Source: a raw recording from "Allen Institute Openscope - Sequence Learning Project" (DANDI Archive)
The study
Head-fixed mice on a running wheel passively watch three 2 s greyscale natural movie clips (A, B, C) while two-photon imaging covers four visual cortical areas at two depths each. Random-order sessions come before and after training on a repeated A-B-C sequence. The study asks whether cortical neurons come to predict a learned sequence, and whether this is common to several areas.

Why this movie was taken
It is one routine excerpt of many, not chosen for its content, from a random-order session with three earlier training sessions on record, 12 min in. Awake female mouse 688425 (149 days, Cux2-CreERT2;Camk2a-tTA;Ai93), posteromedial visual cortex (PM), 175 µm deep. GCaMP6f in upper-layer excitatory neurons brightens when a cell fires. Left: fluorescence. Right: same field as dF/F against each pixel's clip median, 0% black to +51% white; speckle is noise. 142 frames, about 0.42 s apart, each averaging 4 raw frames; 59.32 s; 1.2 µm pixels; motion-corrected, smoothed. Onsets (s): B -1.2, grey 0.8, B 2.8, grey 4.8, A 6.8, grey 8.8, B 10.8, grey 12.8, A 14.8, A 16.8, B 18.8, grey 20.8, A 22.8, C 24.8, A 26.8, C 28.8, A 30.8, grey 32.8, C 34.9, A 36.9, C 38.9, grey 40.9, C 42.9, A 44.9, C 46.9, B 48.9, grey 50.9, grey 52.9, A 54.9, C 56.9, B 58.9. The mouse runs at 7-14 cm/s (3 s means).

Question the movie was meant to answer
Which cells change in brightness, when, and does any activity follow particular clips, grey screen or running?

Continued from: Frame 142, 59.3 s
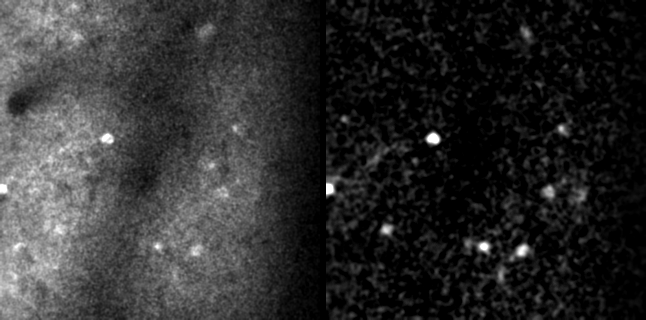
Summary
Layer 2/3 excitatory neurons in PM fired sparsely, usually a few at a time, and GCaMP6f reported each probable burst as a brief rise that mostly cleared within about a second. Activity passed between small sets of cells that recurred at fixed clip phases and at the same positions. In A, one upper-right cell rose in the first 0.5 s and another near the end of all nine clips. Late in B, a left soma peaked at 0.4, 4.6, 12.6, 20.6 and 50.5 s, followed by its neighbour and a ringed lower-right cell. In C, corner sources led in all seven clips, a left soma saturated 1.1-1.5 s in for the first six, and an upper-left soma fired around the end of C (saturated at 26.9, 37.0, 40.8-41.2 and 45.0 s). An upper-left source rose only in grey. Different preceding screens gave similar groups, so shared scene input is the likeliest drive.

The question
Largely answered for clips. Activity patterns at the same phase of the same clip resembled each other (correlation 0.17-0.30) more than those at the same phase of other screens (about -0.02 to -0.07). In another recording of this field three days earlier, cells at the same sites kept their preferences: the right-of-centre B soma, the early-A cell and the C corner sources. Grey drive is selective: the upper-left source rose in six of eight grey periods, counting the double grey once, and a left-of-centre neuron fired strongly or moderately in five (after B, and after A at 33.2-34.5 s) but sometimes in clips. Running shows no link: the area of bright activity did not follow the 3 s mean speed, but the range was narrow and the mouse never stopped. Repeats are few and 0.4 s frames blur onsets. Prediction is not shown.

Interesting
1. Cells may divide a clip into successive moments: in C, corner sources fell before the left soma peaked, then the upper-left soma fired. This could reflect different scene preferences or local recurrent drive. The order is secure, its cause is not. Presenting C's frames shuffled or reversed would help: scene-driven cells should follow their frames.

2. A left-of-centre neuron stayed saturated through a grey-to-grey boundary (53.0-53.9 s), about 2-3 s after B ended. Because it also fired in grey after A, a trace of B is unlikely; grey-linked or spontaneous firing remains. Confidence is low to moderate. Long greys after A, B and C, with many repeats, would separate these.

3. Response strength varies while timing holds. The right-of-centre B soma saturated at 0.0 s, rose weakly in the second B, strongly at 12.2 and 50.1 s, and not clearly in the B at 18.8 s; the left C soma missed the last C. In V1, responses to natural movies are likewise brief episodes that are stable in time but variable in gain across weeks [PMC8397750]. Arousal, adaptation or a focal shift could contribute. Confidence is moderate. Relating single-trial amplitudes to pupil size, speed and axial position across the session would test this.

